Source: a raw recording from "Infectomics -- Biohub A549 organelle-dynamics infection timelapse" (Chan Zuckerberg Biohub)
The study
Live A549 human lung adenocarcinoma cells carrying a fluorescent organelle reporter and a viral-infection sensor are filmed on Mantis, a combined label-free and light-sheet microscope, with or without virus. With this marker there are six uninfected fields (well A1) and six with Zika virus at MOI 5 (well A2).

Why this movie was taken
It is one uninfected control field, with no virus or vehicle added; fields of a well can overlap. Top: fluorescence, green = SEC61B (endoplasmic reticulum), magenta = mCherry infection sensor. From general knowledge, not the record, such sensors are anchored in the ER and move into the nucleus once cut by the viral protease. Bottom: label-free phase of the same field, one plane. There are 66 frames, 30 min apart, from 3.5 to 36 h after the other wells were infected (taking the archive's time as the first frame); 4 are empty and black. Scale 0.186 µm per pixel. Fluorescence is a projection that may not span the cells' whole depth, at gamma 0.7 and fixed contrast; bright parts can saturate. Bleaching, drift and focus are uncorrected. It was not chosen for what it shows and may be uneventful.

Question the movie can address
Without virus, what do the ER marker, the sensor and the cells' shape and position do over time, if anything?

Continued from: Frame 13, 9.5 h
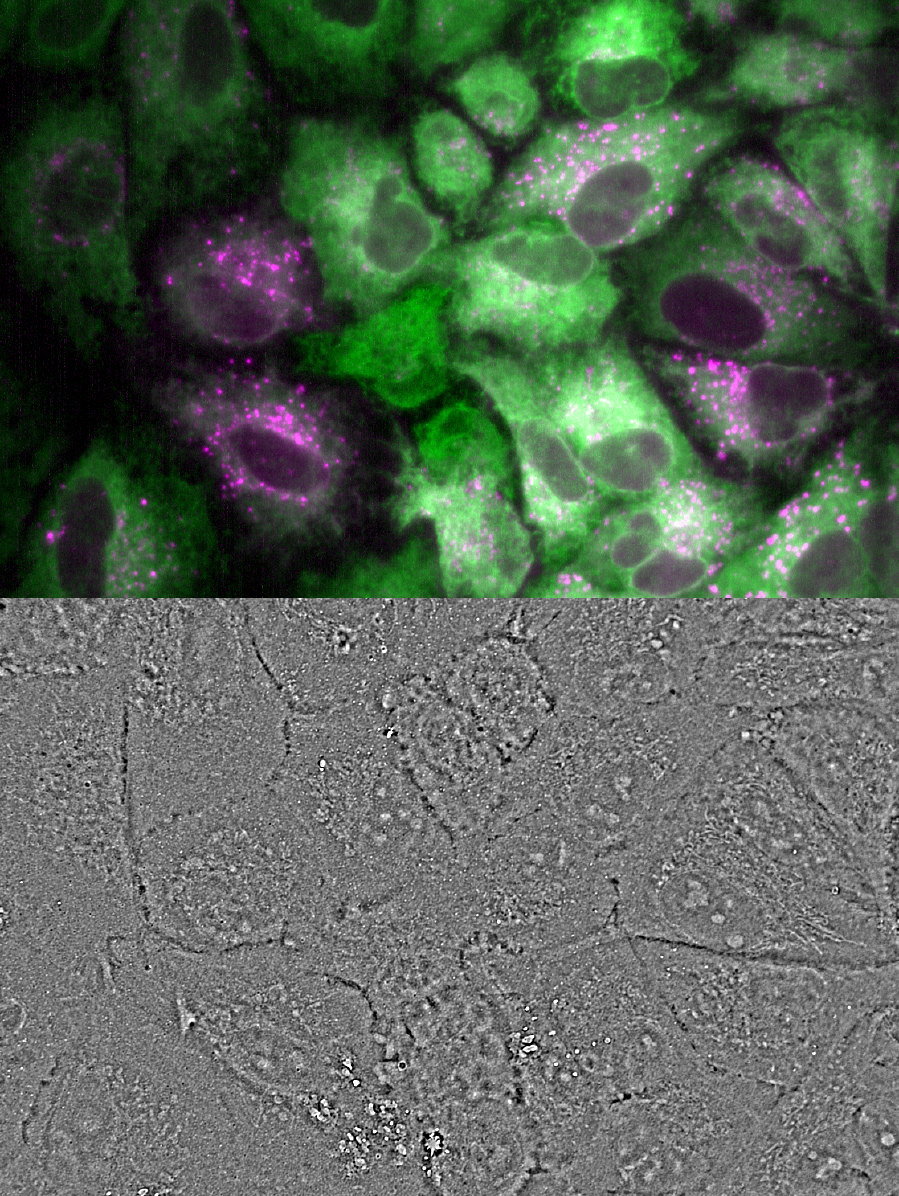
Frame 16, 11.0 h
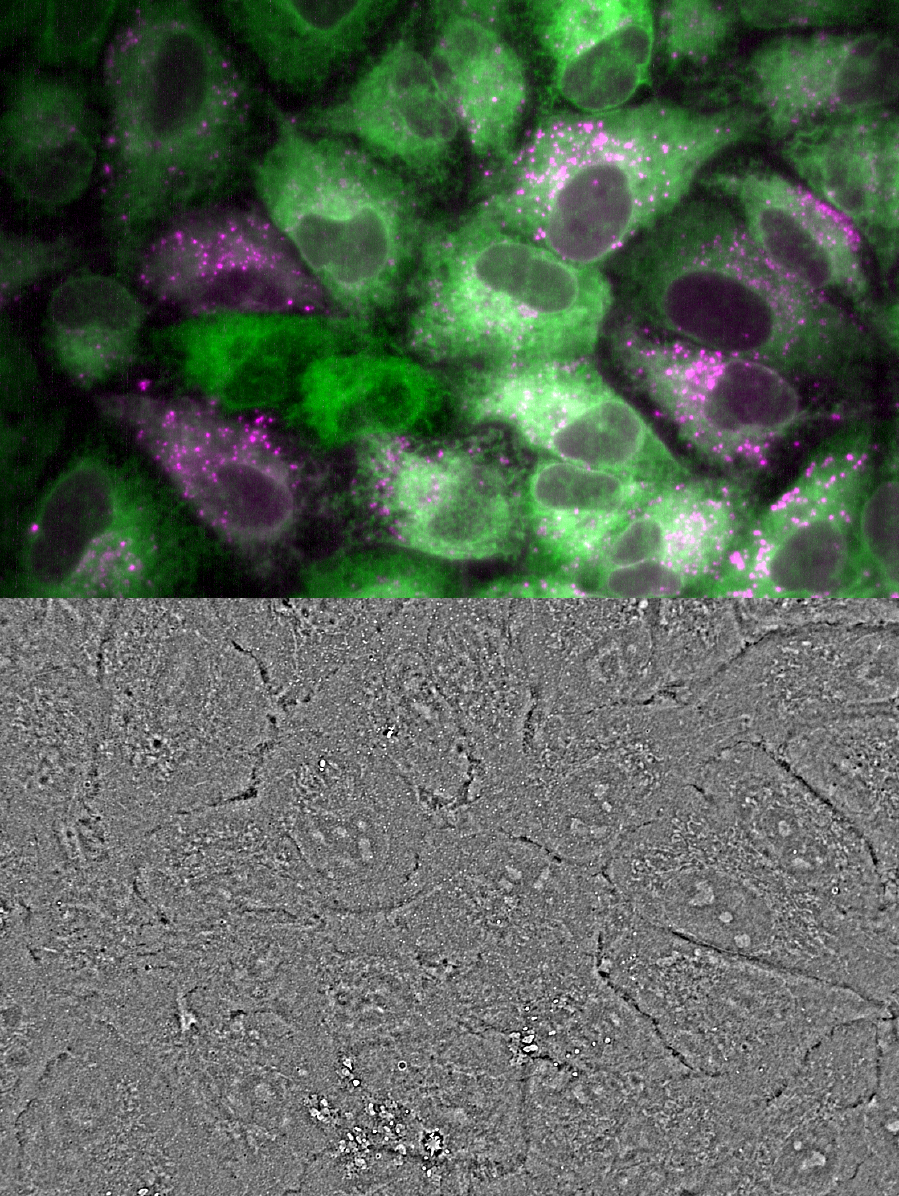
Another cell, at the left edge, has divided. It was flat with an oval nucleus at 9.5 h; by 10.0 h it had rounded up, with parallel retraction fibres in phase and a dark, ER-free zone across its middle, probably aligned chromosomes. Two daughters were visible at 10.5 h, and by 11.0 h they lie well apart, each with a rimmed nucleus.

The earlier daughters are settling into the sheet. The SEC61B-rich pair has spread sideways between two sensor-rich neighbours, and their nuclei have enlarged. The pair above the centre has flattened, with one nucleus now lobed, so post-mitotic folding recurs in another division.

The once-retracting neighbour below them has re-spread: a lacy ER network with sensor puncta now fills the space that pair vacated. Its withdrawal was therefore reversible, perhaps crowding or migration, not death.

Nuclear sensor haze shows no clear build-up, even with repeated divisions.

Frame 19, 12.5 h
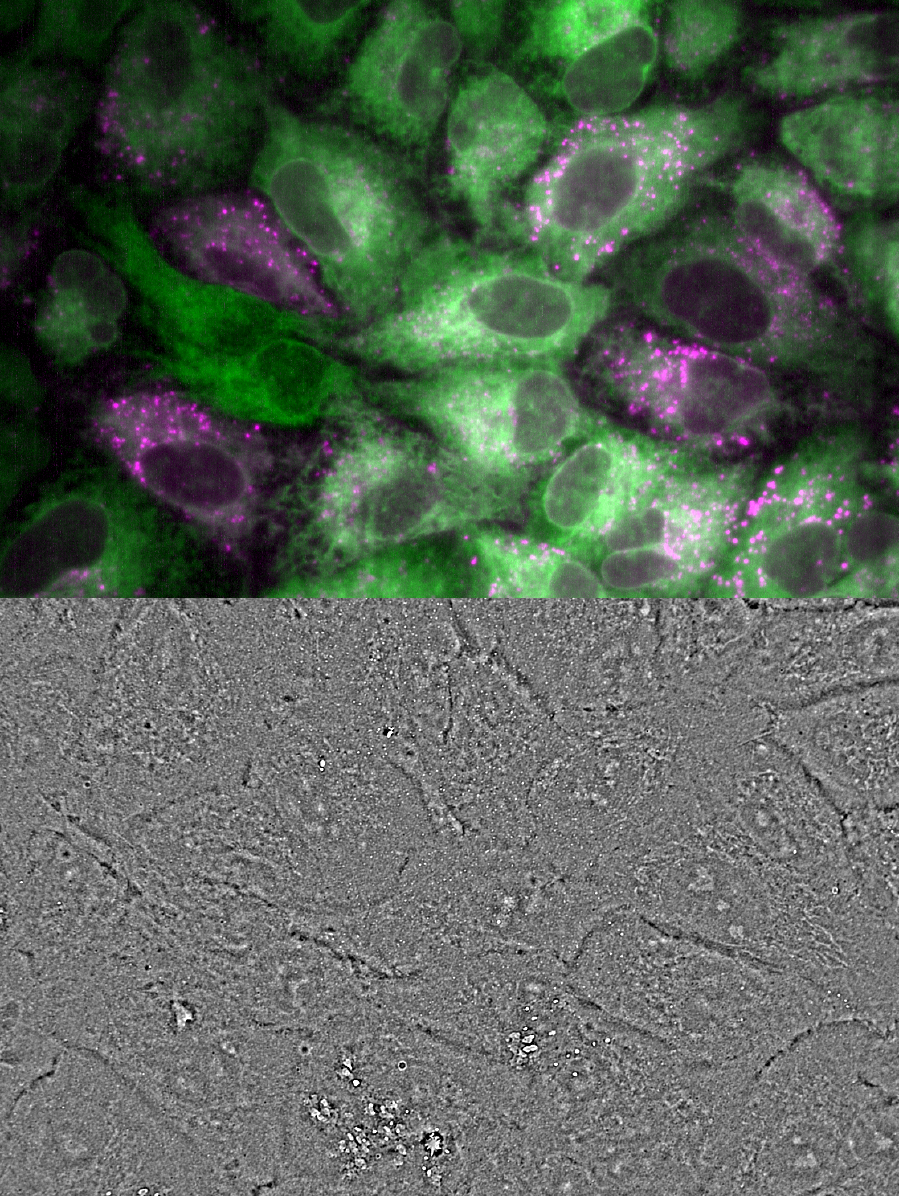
The sheet is rearranging by migration and spreading, with no new division evident. The SEC61B-rich daughters show it best: the left one has stretched steadily since 11.5 h into a long ER-filled process between its sensor-rich neighbours, with matching oblique edges in phase. Its sister now has a smooth, clearly rimmed nucleus. The pair above the centre has separated, the right daughter moving down, probably by active crawling, although neighbours could also be pushing it.

The re-spread neighbour below the SEC61B-rich pair extends more lacy ER toward the lower-left sensor-rich cell, perhaps with ER tubules following a thin advancing margin.

Two notched or creased central nuclei have become smoother ovals, again fitting reversible folding. At the left edge, one recent daughter now has small rounded compartments beside its main nucleus; lobes, or small separate nuclei from missegregation, remain possible.

Sensor puncta regroup around nuclei, but the well-focused nucleus of the lower-left sensor-rich cell stays dark, so movement brings no sign of sensor release.

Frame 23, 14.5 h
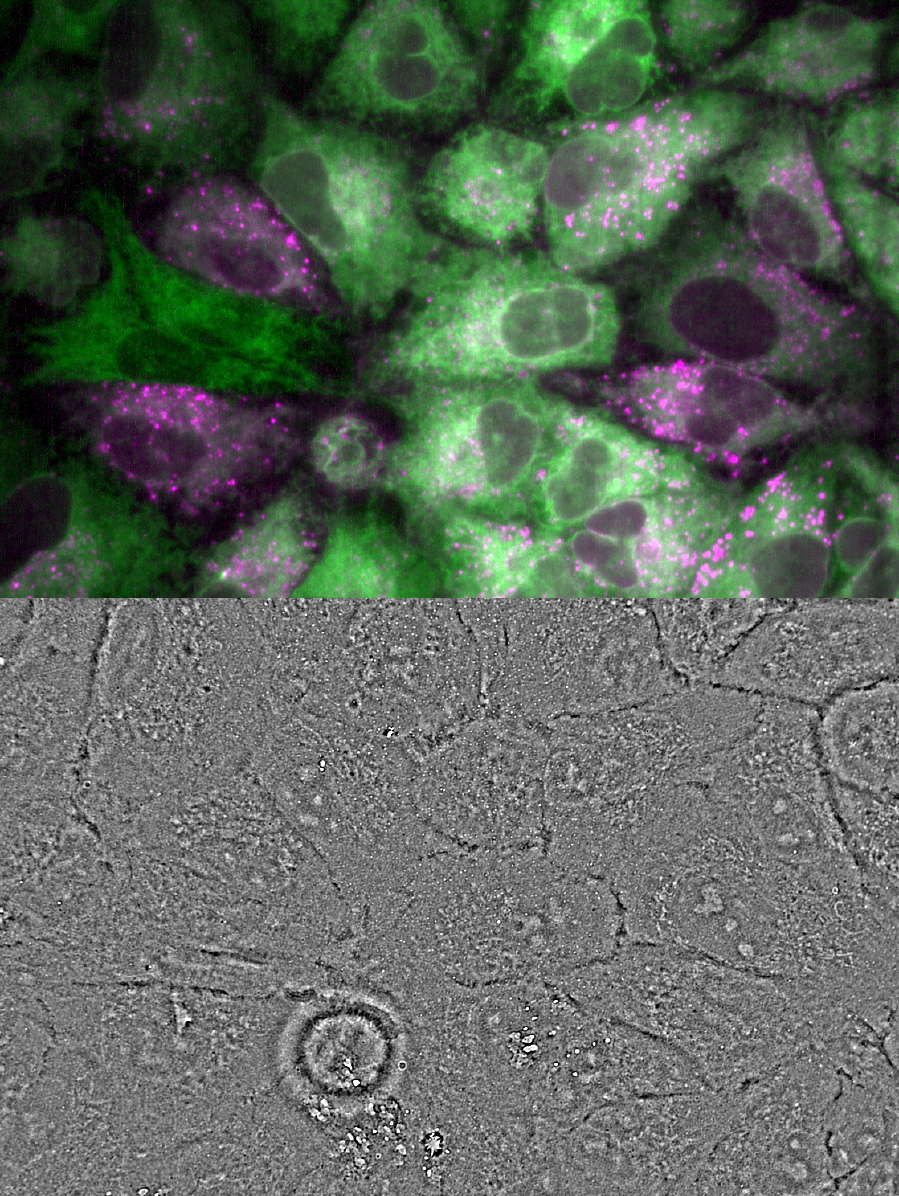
The re-spread neighbour below the SEC61B-rich pair has detached most of its body from the sheet and rounded up. Its lacy ER was still spread at 13.5 h; by 14.0 h it had pulled in from the right and shifted up toward the pair, and by 14.5 h it is a small sphere within a thick phase ring. Coarse ER now encloses and crosses irregular dark areas. Condensed chromosomes excluding ER would fit mitosis, but shrinkage and ER vacuolation in a dying cell could look similar. No aligned plate or separating chromosomes are visible, so its fate is open.

The SEC61B-rich daughters have fanned out leftward, with fringed ER edges. Above the centre, one recent daughter has contracted into a compact cell with spiky margins, without the phase rim of full rounding.

The central nucleus was creased at 13.0 h, smooth at 13.5 h and creased again by 14.5 h, further support for reversible envelope folding. Clear nuclei still show no sensor build-up.

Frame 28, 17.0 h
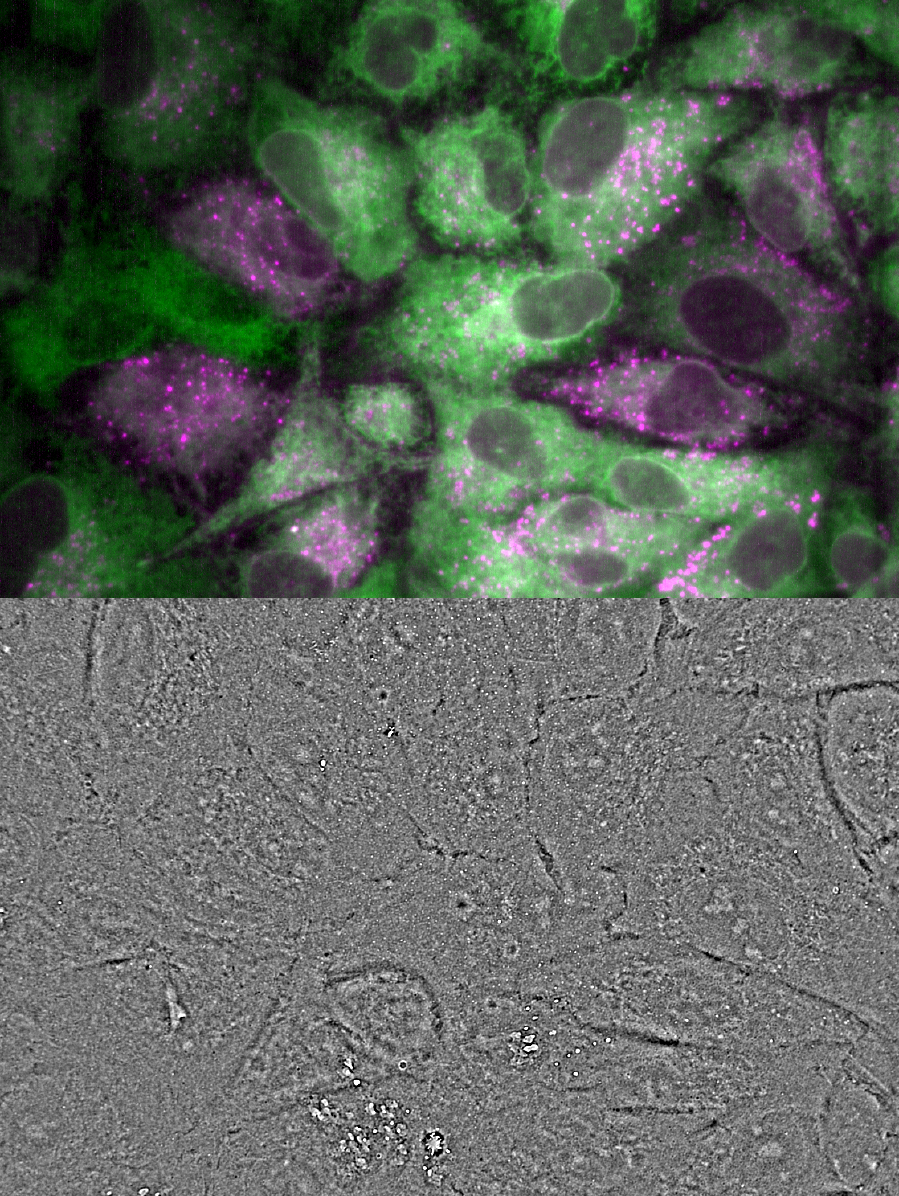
The rounded cell below the SEC61B-rich pair was in mitosis, which settles its open fate: by 15.0 h it had divided into two adjoining spheres, so the irregular dark areas were probably condensed chromosomes. The right sister lay largely outside the fluorescence depth at first, and both showed ER and sensor puncta by 15.5 h. The sisters then re-attached at different speeds. The left one flattened by 16.0 h and now reaches out long, ER-containing processes, while the right one lost its thick phase rim only by 16.5 h and remains compact, without a clear nucleus. Uneven adhesion or room to spread could explain the difference.

The compact cell above the centre now shows a rimmed nucleus beside its ER, so its contraction was not a step into division. The central nucleus has stayed smooth since 15.0 h. Near the lower edge, two rimmed nuclei that had abutted since about 9 h have drawn apart since 15.0 h within what looks like one cytoplasm; a binucleate cell is likelier than a deep fold, though overlapping cells remain possible.

The lower-left sensor-rich cell's nucleus is now obscured. Its puncta stay discrete, so overlap or defocus is likelier than sensor release; clear nuclei elsewhere remain dark.

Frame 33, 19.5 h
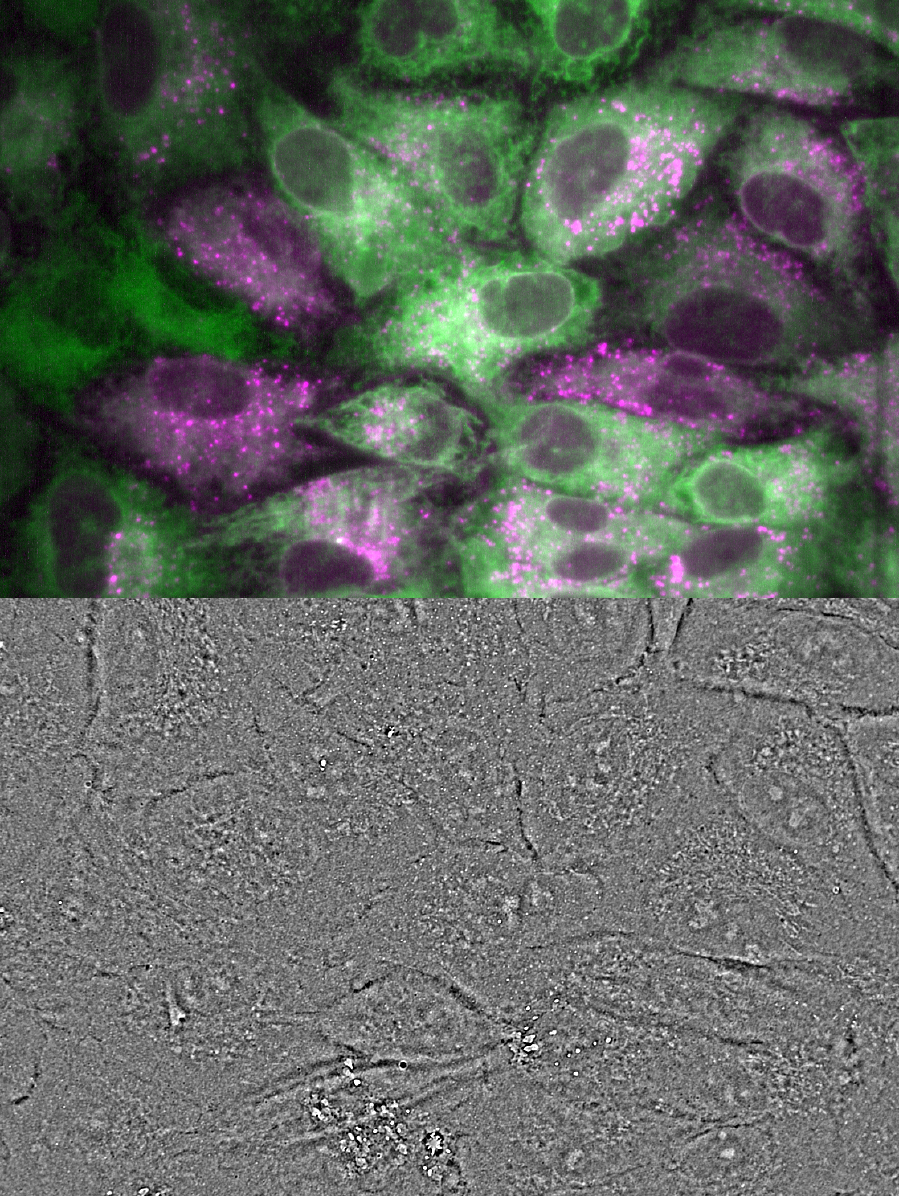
The slower right daughter of the last division has finally re-entered the sheet. It was still a compact ball at 17.0 h, already fringed by a thin margin; ER strands then filled that margin, and a rimmed nucleus became clear around 18.5 h beside clustered sensor puncta. By 19.5 h it is spindle-shaped with coarse peripheral ER, so its lag was delayed spreading, not death. ER probably extends along microtubules as adhesion flattens the cell. Its sister has withdrawn its long upward process and now appears to overlap the sensor-rich cell at the lower edge, where phase shows parallel strands, possibly tension-bearing fibres or membrane folds.

The spiky cell above the centre has re-spread with lacy ER, while the central nucleus is creased again. The paired nuclei near the lower edge remain separate within apparently shared cytoplasm, favouring a binucleate cell.

The lower-left sensor-rich cell's nucleus has reappeared dark and free of concentrated sensor, supporting overlap or defocus earlier. No new division is evident.

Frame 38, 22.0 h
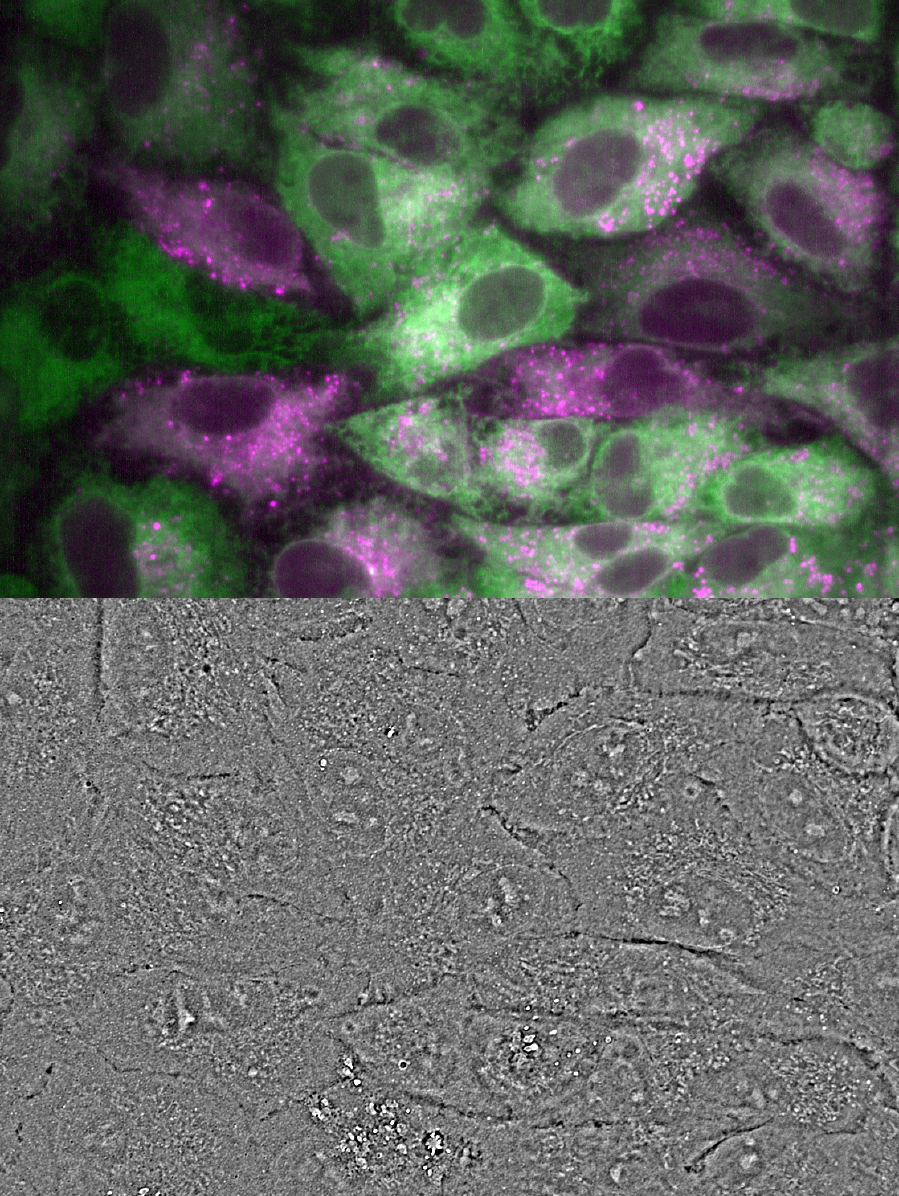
The earlier-flattening daughter of the last division has crawled past its sister to lie on her other side. Stretched diagonally over the sensor-rich cell at the lower edge at 19.5 h, it narrowed by 20.5 h to a strip running beneath its sister, withdrew its long tail by 21.0 h as a rimmed nucleus emerged at the far end, and looked compact within a phase rim at 21.5 h. By 22.0 h it has re-spread, lacy ER filling its lower margin; the pair born as left and right have thus exchanged places. Actomyosin contraction probably pulled in the tail once its adhesions released. The parallel phase strands left with it, so they were probably its own taut fibres or folds.

The neighbour on its other side now has a narrower, indented nucleus, upright since about 21.5 h, perhaps because the newcomer squeezes it. The central nucleus, by contrast, has smoothed.

Near the right edge, a small rounded cell with coarse ER appears within a phase ring. It may be a new daughter, but chromosome separation was not seen.

Clear nuclei still lack concentrated sensor, even in strongly deformed cells.

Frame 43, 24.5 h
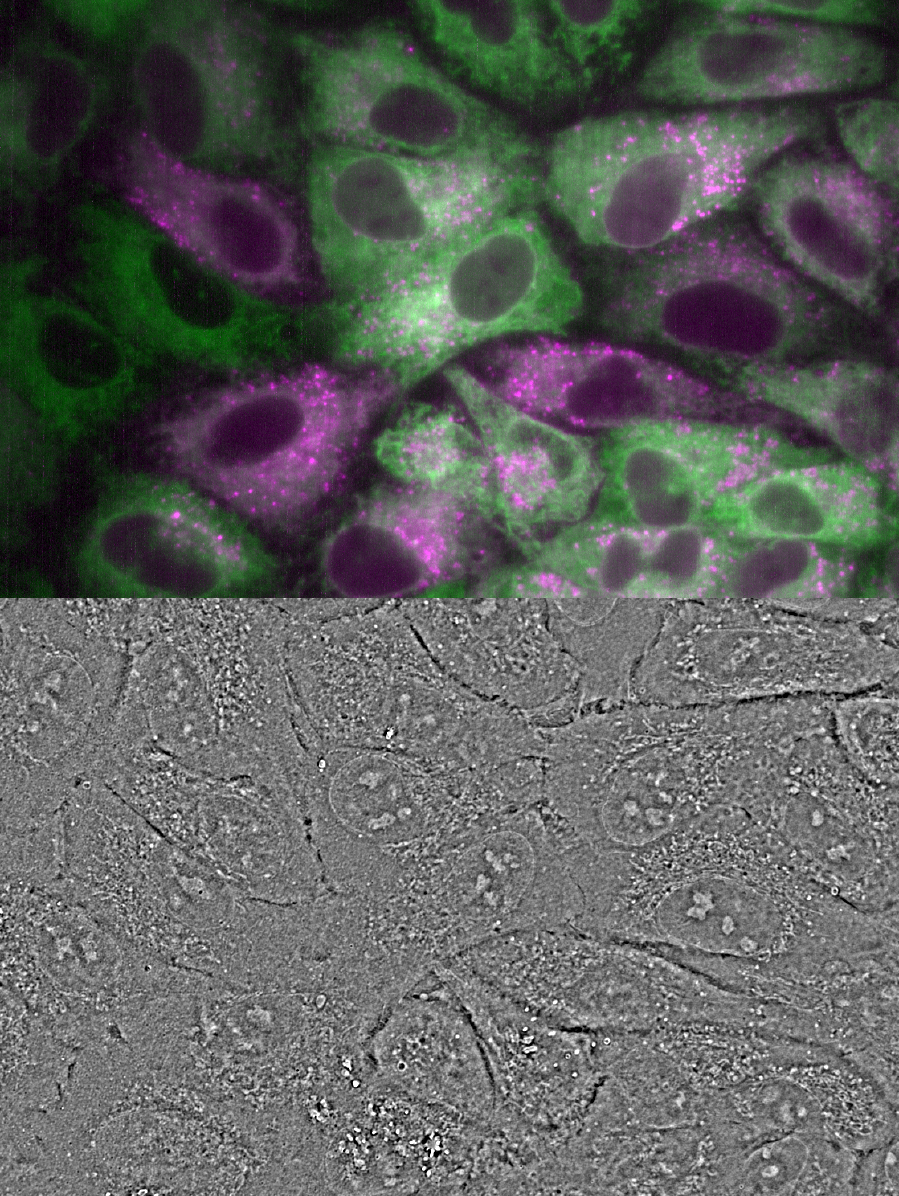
The two sisters born near 15 h are sliding over and then away from each other, so their reunion was brief. Side by side at 22.0 h, they overlapped until a border was hard to trace by 23.0–23.5 h. By 24.0 h a dark cleft had opened between them, with a sharp edge in phase, so they had overlapped rather than fused. The sister now on the right draws its ER into a tapering process, probably still anchored at its tip. The one now on the left, probably the slower spreader, has shrunk to a compact body with coarse ER and no clear nucleus. Cortical contraction with weak adhesion is the likeliest cause; mitosis so soon after birth would be unusual, and early death cannot be excluded.

The right-hand neighbour's narrowed nucleus has broadened again as the pair moved off, which fits release from squeezing.

At the lower edge, the paired nuclei turned together from stacked to side by side, further favouring one binucleate cell.

Clear nuclei, including the SEC61B-rich daughters', still lack concentrated sensor.

